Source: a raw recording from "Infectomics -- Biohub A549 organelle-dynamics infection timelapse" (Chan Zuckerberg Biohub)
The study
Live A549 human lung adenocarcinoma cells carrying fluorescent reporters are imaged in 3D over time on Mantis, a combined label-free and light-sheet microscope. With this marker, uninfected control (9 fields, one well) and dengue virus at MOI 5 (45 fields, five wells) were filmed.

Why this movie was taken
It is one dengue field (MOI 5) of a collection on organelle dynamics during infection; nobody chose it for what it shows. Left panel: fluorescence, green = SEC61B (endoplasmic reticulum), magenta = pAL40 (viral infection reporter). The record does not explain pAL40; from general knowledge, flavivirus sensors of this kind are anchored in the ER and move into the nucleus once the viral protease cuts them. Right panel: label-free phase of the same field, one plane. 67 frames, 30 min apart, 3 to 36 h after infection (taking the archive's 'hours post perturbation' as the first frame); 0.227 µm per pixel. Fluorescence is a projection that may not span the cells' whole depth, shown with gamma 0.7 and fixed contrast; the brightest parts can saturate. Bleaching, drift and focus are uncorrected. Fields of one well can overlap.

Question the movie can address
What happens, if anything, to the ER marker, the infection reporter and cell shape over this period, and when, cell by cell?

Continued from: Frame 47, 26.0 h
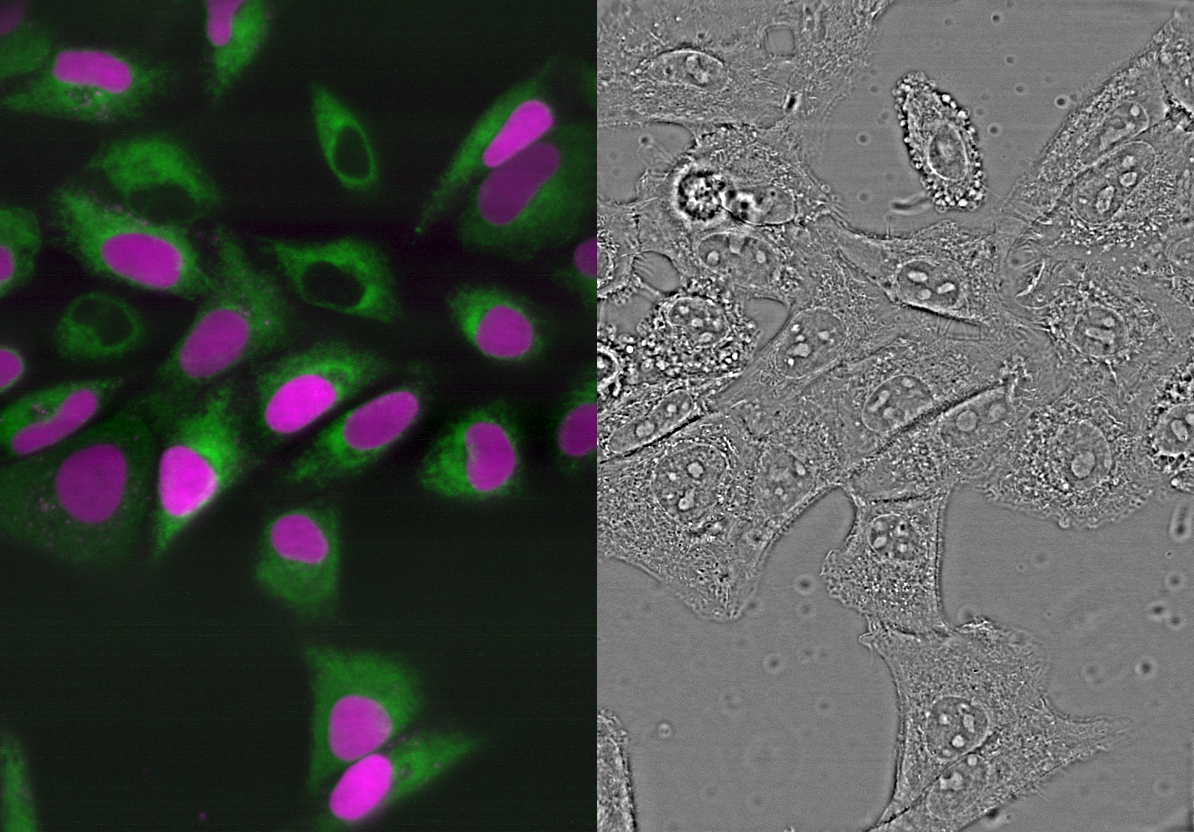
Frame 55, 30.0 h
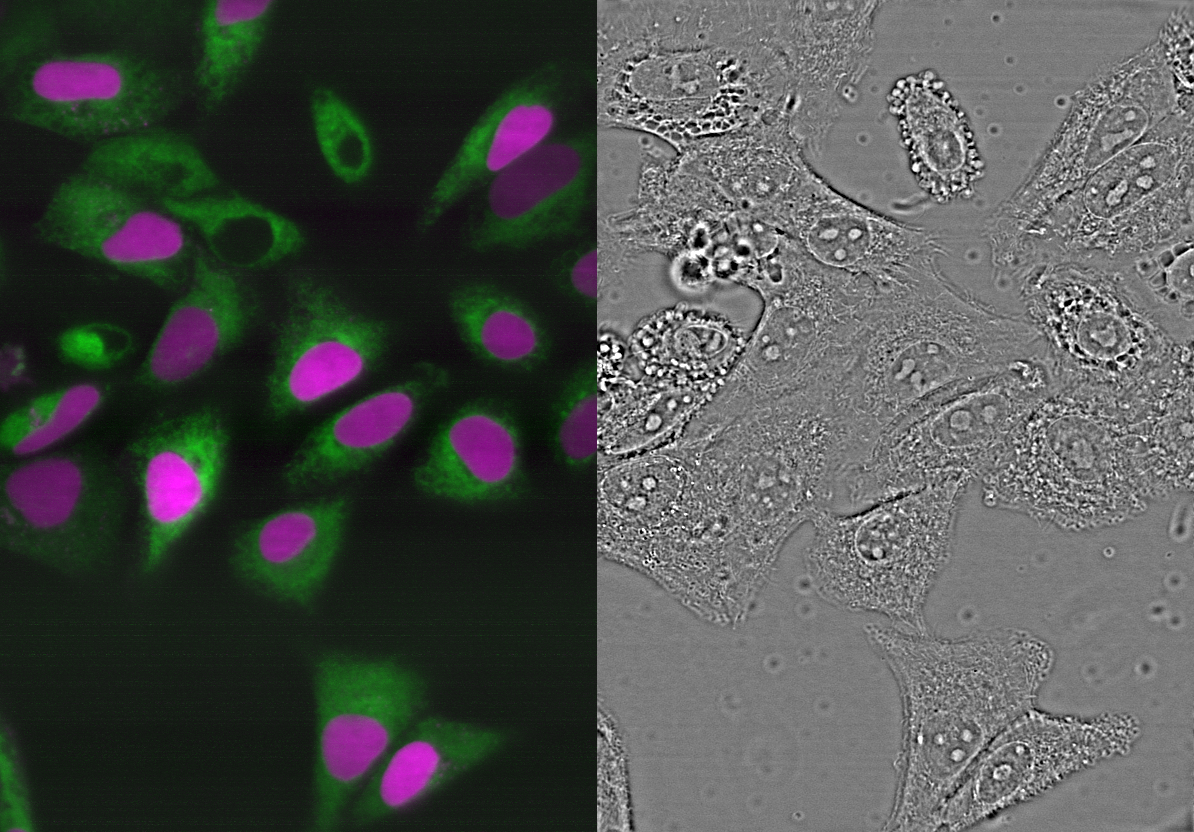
Vacuoles now appear in cell after cell. The small pAL40-poor cell near the left edge leads: at 26.5 to 27.5 h dark spaces ring its nucleus, their walls outlined by SEC61B. The pAL40-filled cell just below develops larger ones by 27.0 h, which shrink by 29.5 h. A cell partly in view at the right edge has them by 29.5 h, the upper-left pAL40-filled cell develops a honeycomb by 29.5 to 30.0 h, and a right-hand cell contracts with similar perinuclear coarsening. Swollen ER, or ER pressed between endosomes, would fit. Related Zika virus produces ER-derived vacuoles [PMC6971992]; whether dengue does so here is a guess. Nuclei stay filled in the pAL40-positive cells, so vacuolation is not immediate death.

A second death is likely. The granular cell at the left edge loses its filled nucleus: from 27.0 h its pAL40 is mottled fragments, and by 30.0 h blebs remain there. Nuclear breakdown fits this better than mitosis, since no daughters reload, but the cell is only partly in view.

The small pAL40-poor cell loses its vacuoles by 28.0 h, contracts and beads, and its SEC61B gathers into a dense mass on one side of the nucleus by 29.5 h. Its infection status is unreadable.

The right-edge cell that had contracted flattens without dividing. The perinuclear ER in the lower-edge cell does not intensify further, weakening the idea of progressive remodelling there.

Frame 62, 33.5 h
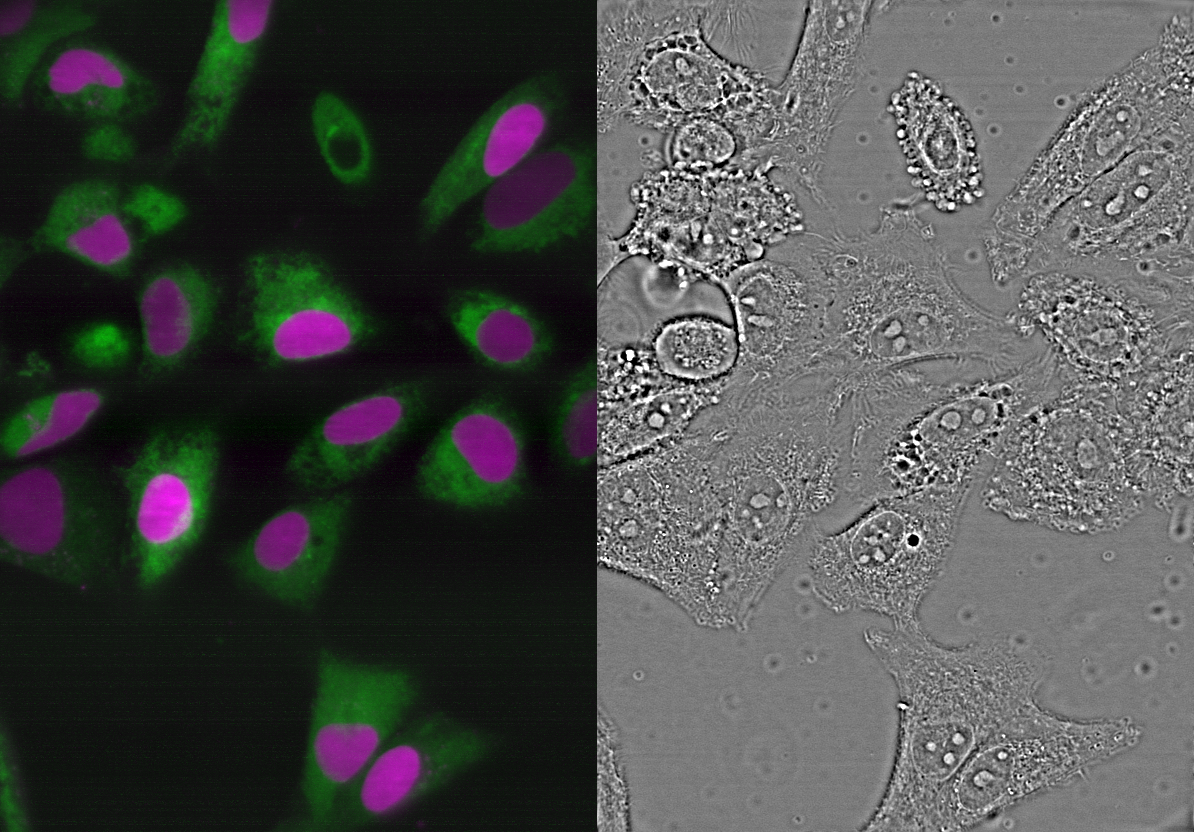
Vacuolation moves through the pAL40-filled cells and reverses in most of them. The right-hand cell's vacuoles are largest near 31.0 h and much reduced by 33.5 h; the dimmer upper-right cell fills its margins with them at 31.5 to 32.5 h and has nearly cleared by 33.5 h; the central cell gains its own from 32.5 h. The upper-left cell keeps its honeycomb, and its nucleus becomes kidney-shaped. All these nuclei stay filled, so the cells swell and recover without losing nuclear integrity.

Several pAL40-poor cells collapse. In the upper group, two adjacent ones stay spread to 32.0 h. The right one draws in around a shrinking nuclear gap by 32.5 h, and by 33.0 h both are small, compact bodies with no clear SEC61B rim. Early death, mitotic rounding and strong reversible contraction all remain possible until daughters, debris or respreading appear. Their infection is unreadable.

In the small left-edge cell the nuclear gap closes after 30.0 h, SEC61B stays a dense mass, and by 32.0 h the beaded edge gives way to a smooth outline: either a failing membrane or an end to blebbing. The isolated pAL40-poor cell keeps its nuclear rim despite beading.

The punctate cell contracts and its nucleus becomes angular. In the bright lower-edge cell, SEC61B increasingly overlaps one nuclear face at 33.0 to 33.5 h, partly reviving the idea of ER gathering, though nuclear tilt could contribute.

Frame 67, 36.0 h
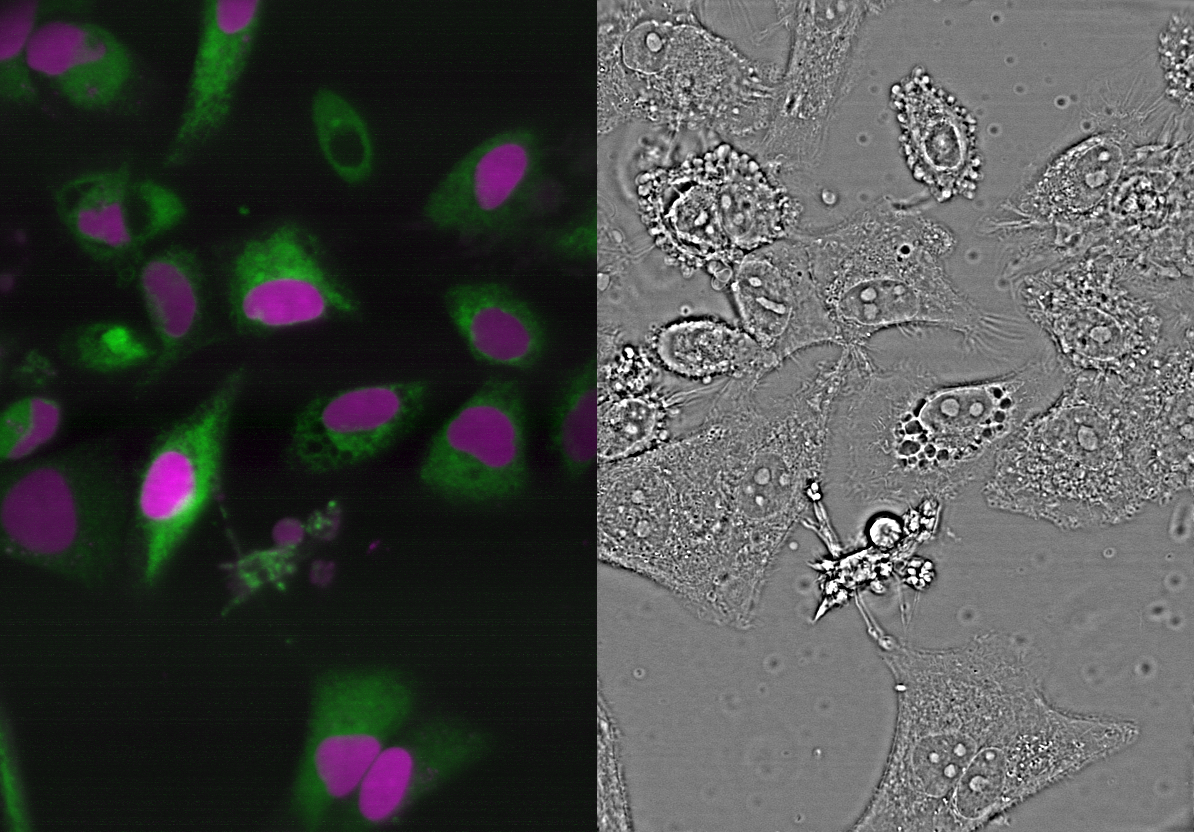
A sensor-positive cell dies, almost certainly by apoptosis. The lower-tip cell is spread with a filled nucleus at 34.5 h. By 35.0 h it has rounded and blebbed around a shrunken nucleus, and by 36.0 h it has broken into beaded fragments, some pAL40 remaining in a round body. Fragmentation without daughters excludes normal division. Late dengue damage is plausible, but timing alone cannot prove it.

The dimmer upper-right cell may be following. At 35.0 h its nucleus has shrunk, a haze of pAL40 lies outside it and SEC61B is pulled to one side; by 36.0 h the nuclear pAL40 is almost gone and the cell is a coarse granular body. Without smooth rounding, death is likelier than mitosis, though no fragments are seen yet.

Vacuoles enlarge in the central cell, with SEC61B walls around dark lumens. Swollen ER or ER squeezed between endosomes would fit. The upper-left cell loses its vacuoles and flattens, so its vacuolation too was reversible.

Two of the collapsed pAL40-poor cells prove to be alive: the left-edge cell respreads on fibres, and one compact upper cell regains a nuclear gap. The other upper cell rounds off and its SEC61B fades, supporting death.

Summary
Dengue makes its proteins at the ER, and its protease, if pAL40 is the assumed ER-anchored sensor, frees the reporter to enter the nucleus. At 3 h pAL40 lies mainly on the SEC61B-marked ER and in puncta. The broad cell switches first, its nucleus brightening from 5.5 to 6 h; its neighbour and the cell below the upper group follow at 6 to 8 h, three more cells from about 9 h, and the central cell from 12 to 13.5 h. By 17 h nearly all readable cells have filled nuclei. Reporter-filled cells still divide: pAL40 disperses when the nuclear envelope opens, then reloads into daughter nuclei within about half an hour. Eleven cells, two of them pAL40-poor, enter mitosis between 6 and 20 h; no later division is clear. The lobed-nucleus cell dies at 20.5 to 21 h and a left-edge cell probably at 27 to 30 h. From 26.5 h vacuoles appear in one cell after another, mostly reversibly, while some pAL40-poor cells contract or bead. The lower-tip cell fragments at 35 to 36 h. Most sensor-positive cells survive.

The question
The movie answers well for the reporter and partly for the rest. pAL40 moves into nuclei at a different time in each cell (3, 11 and 17 h frames). In two uninfected fields, from one well, cells spread and divide to 36 h without this filling, and two dengue fields from other wells show it on a similar schedule, so it depends on infection and not on flattening, division or culture time. Viral protease is the likely cause; a similar sensor behaves this way from about 8 h [PMC9640912], but nothing here identifies pAL40 or detects the protease directly. pAL40-poor cells cannot report infection. SEC61B shows no uniform change: one-sided gathering occurs in some cells, including pAL40-poor and uninfected ones, and SEC61B-walled vacuoles in at least seven cells late. Shape changes are mitosis, reversible beading and vacuolation, and scattered late collapse (22.5 and 36 h frames). Switched cells often survive the rest of the movie, so switching does not predict prompt death, and dengue is unproven as its cause.

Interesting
1. Eleven mitoses begin by 20 h and none is clear in the last 15 h, despite more cells. The two uninfected fields go on dividing through these hours although they grow more crowded, so crowding alone is a poor explanation. Infection may permit early mitosis and suppress it later; I am moderately confident, because the counts are small and rounded cells still appear late in other dengue fields. Counting mitoses against time since switching, in many fields, would test it.

2. Vacuolation passes from cell to cell between 26.5 and 36 h and usually clears within a few hours, in pAL40-filled and pAL40-poor cells alike. Two other dengue fields show similar cells; the uninfected fields show only a few isolated dark vacuoles. Swollen ER, as reported for Zika virus [PMC6971992], or ER pressed between endosomes would fit. I am fairly sure the vacuoles are reversible, not what they are; a luminal ER marker with an endosome dye, or electron microscopy, would distinguish these.

3. An isolated pAL40-poor cell blebs on and off for hours with its nuclear rim intact. This suggests persistent cortical contractility, not committed death, with moderate confidence; its infection is unknown. ROCK inhibition, a caspase reporter and endpoint staining for dengue NS3 would test this.

